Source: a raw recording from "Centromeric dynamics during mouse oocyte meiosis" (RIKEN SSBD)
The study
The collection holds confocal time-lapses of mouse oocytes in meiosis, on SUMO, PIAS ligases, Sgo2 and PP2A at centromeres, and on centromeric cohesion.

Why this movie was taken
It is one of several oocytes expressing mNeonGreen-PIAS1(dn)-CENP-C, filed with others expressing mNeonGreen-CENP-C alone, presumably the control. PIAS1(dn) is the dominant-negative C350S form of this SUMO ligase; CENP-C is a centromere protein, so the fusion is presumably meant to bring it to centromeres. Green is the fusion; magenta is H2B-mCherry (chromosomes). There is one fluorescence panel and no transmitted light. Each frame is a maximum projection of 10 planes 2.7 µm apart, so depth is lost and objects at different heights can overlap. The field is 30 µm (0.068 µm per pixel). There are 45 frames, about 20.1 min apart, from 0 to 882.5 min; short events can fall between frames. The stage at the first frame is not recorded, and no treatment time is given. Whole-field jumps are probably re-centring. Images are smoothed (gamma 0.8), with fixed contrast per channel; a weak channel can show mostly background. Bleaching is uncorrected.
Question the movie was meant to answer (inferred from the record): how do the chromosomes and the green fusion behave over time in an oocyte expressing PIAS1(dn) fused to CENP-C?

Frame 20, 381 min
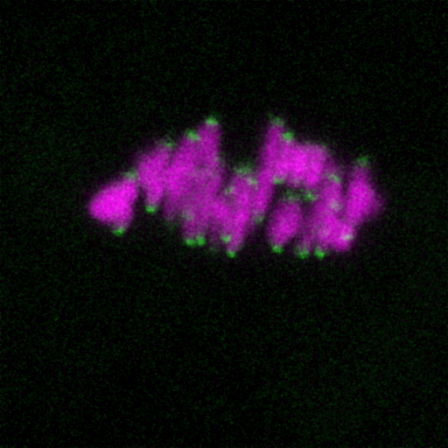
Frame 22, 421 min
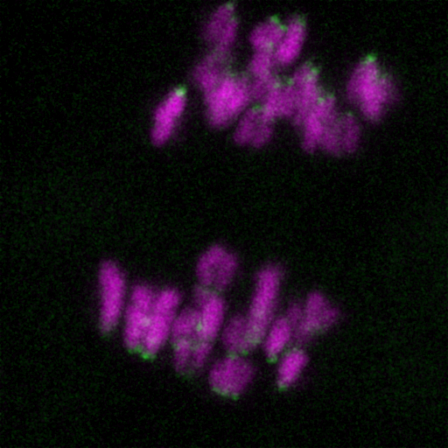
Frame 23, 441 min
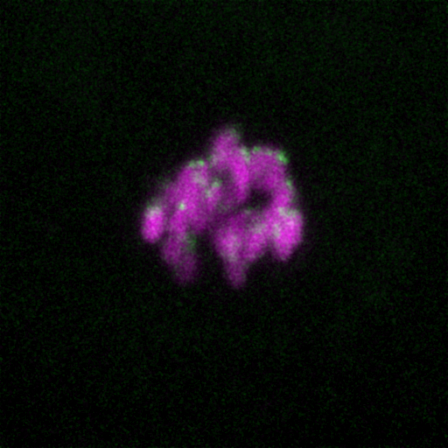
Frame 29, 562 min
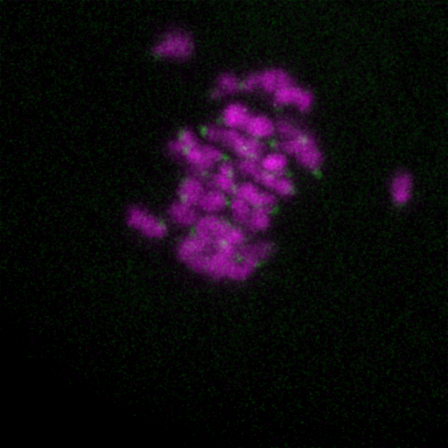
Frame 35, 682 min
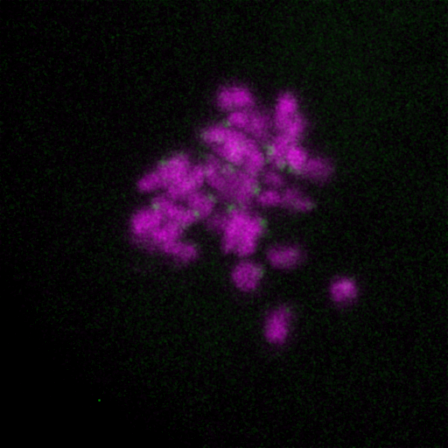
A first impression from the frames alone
Sister chromatids seem to part during entry into meiosis II, about 80-120 min after homologues segregate, and not at anaphase I itself. Seen: homologues are apart at 421 min. Detached bodies at 481-501 min still carry at least two fusion foci and pair-sized H2B-mCherry. By 521-542 min the set has scattered into small, mostly single-focus bodies. Known: if Sgo2-PP2A protection fails, separase should cleave pericentromeric Rec8 at anaphase I. Inference: cohesion could be lost at anaphase I while sisters stay passively together through catenation, compaction or lack of pulling, until the meiosis II spindle separates them. Alternatively, residual cohesin is removed later. The delay separates a protection defect at anaphase I from later cohesion fatigue, which the end state alone cannot do.

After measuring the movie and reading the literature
Sister chromatids seen apart only after anaphase I
In mouse eggs carrying a blocked SUMO enzyme fused to a centromere protein, the few paired sister chromosomes that can be seen singly stay together through the first division, and most are apart about one and a half hours later, as the second division begins.

What is missing comes first. Neither CENP-C control opened reaches anaphase I in the frames viewed (0 of 2), and there is no cohesin stain or 3D stack. The movies can time visible separation; they cannot show its cause or when cohesin is lost.

A mouse oocyte should part homologues in meiosis I and keep sister chromatids joined until meiosis II. In this oocyte, expressing dominant-negative PIAS1 fused to CENP-C, homologues are apart at 421 min, the retained set compacts, loosens at 501 min and scatters by 521-542 min. With one rule for all movies (threshold 30), stray bodies at frame 26 hold 111 and 116 units of H2B, while scattered bodies have a median of 49.5 and none of 14 exceeds 71. Against this, one dim body in frame 24, a saturated frame, reads only 31, and the frame 22 bodies (151, 197) are no smaller than meiosis I bodies (median 175). Only one of three stray bodies in frames 25-26 has two resolved foci.

The order of events repeats in 3 of 3 sibling oocytes. L12 gives the clean scale: 171 for meiosis I bodies, 81 and 90 at frame 25, 42.5 after scattering, with 39 basins at frame 27. L26 and L23 each add only one post-anaphase body, 95 and 76. Altogether 6 of 7 such bodies in four oocytes look dyad-sized. Larger bodies persist after scattering in L12 (3 of 16), L26 (3 of 17) and L23 (2 of 14), so separation is not shown to be complete.

Projection could contribute: it hides overlaps, is not linear in DNA and makes defocused bodies dim, and green halves. Neither easily produces both a fall in H2B per body in four oocytes and about 39 bodies in L12. The 15-20 min sampling sets the precision; stray bodies may not represent the clump.

So visible separation of most sisters is delayed to entry into meiosis II. That cohesin is lost then is inferred. Passive holding after cleavage at anaphase I remains open: single sisters are said not to occur on Sgo2 knock-out anaphase I spindles, so the delay does not exclude a protection defect as the reader claimed.

This is not new. The nearest paper opened, PMC12436617, states that PIAS and SUMO are needed to maintain pericentromeric cohesin after anaphase I, citing Ding et al. 2018, the likely source, whose title makes the same claim. That paper was not available to read. Only the rough per-body timing is left, and it may already be plotted there.

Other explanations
1) Cohesin cut at anaphase I, sisters held passively (compaction, catenation, common pulling) until the meiosis II spindle acts. For: in Sgo2 knock-outs single sisters on anaphase I spindles are said not to occur, so the delay does not rule out a protection defect, contrary to the reader. Against: the PIAS/SUMO need is reported as after anaphase I. Not separable here. About 0.2.
2) Optics: bleaching, projection, decompaction. For: green halves; max projection is not linear in DNA and defocused bodies read low. Against: H2B per body falls in the same direction at three thresholds in L14 and L12, and basins reach 39 in L12 frame 27. About 0.06.
3) Cohesion fatigue in metaphase II. Against: scattering starts within 20-40 min of decompaction, before a plate. About 0.03.
4) Overexpression, light or the CENP-C tag. Not excluded, as 0 of 2 opened controls reach anaphase I. Concerns cause, not timing.

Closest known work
Nearest opened: PMC12436617. It states the SUMO/PIAS requirement after anaphase I (citing Ding 2018) and shows single sisters by metaphase II when separase stays active through the meiosis I-II transition. Same window; different cause; fixed spreads, not live timing. Left as new: only a rough per-body timing from deposited movies, which the source paper may already plot.
Ding et al. 2018 (no PMC id found, not opened): same system and, by file name and title, the same movies and claim.
PMC5612927 (opened): Mps1 inhibition or Sgo2 loss gives single sisters by metaphase II; places the falling apart in anaphase I.
PMC8629431 (opened): some REC8 persists to telophase I in normal oocytes; no SUMO passage found.
PMC9858517 (opened): chromatids scatter after Rec8 degradation in metaphase II eggs; later stage.
PMC4536785 (opened): Arabidopsis pans1 loses centromeric cohesion in interkinesis.
PMC8013787, PMC10172491, PMC11496499 (opened with find): nothing on this result in what was returned.

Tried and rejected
Focus counts per body: low threshold merged clumps and noise foci inflated counts (over 200 in frame 8); not used. Chromatid counting in L14: overlap limits it to 16-33 basins in frames 22-29. Whole-set H2B as normaliser: projection loses overlapped signal. Focus neighbour distance: confounded by spreading and not consistent; in L12 0.38, 0.29, 0.39, 0.16, then 0.60 at frames 25-29. Two or more crops of main frames 27-28 in a check missed the body; not used. Rank tests: L14 p=0.019 and 0.026, L12 0.034 and 0.053, L23 0.067, 0.12 and 0.0035, at the thresholds that allowed them; L26 never had enough bodies. Bodies recur across frames, so these p-values are only a guide. The low L23 value comes mostly from frame 23, which is anaphase itself. L3 and L7 not opened (five-movie limit).

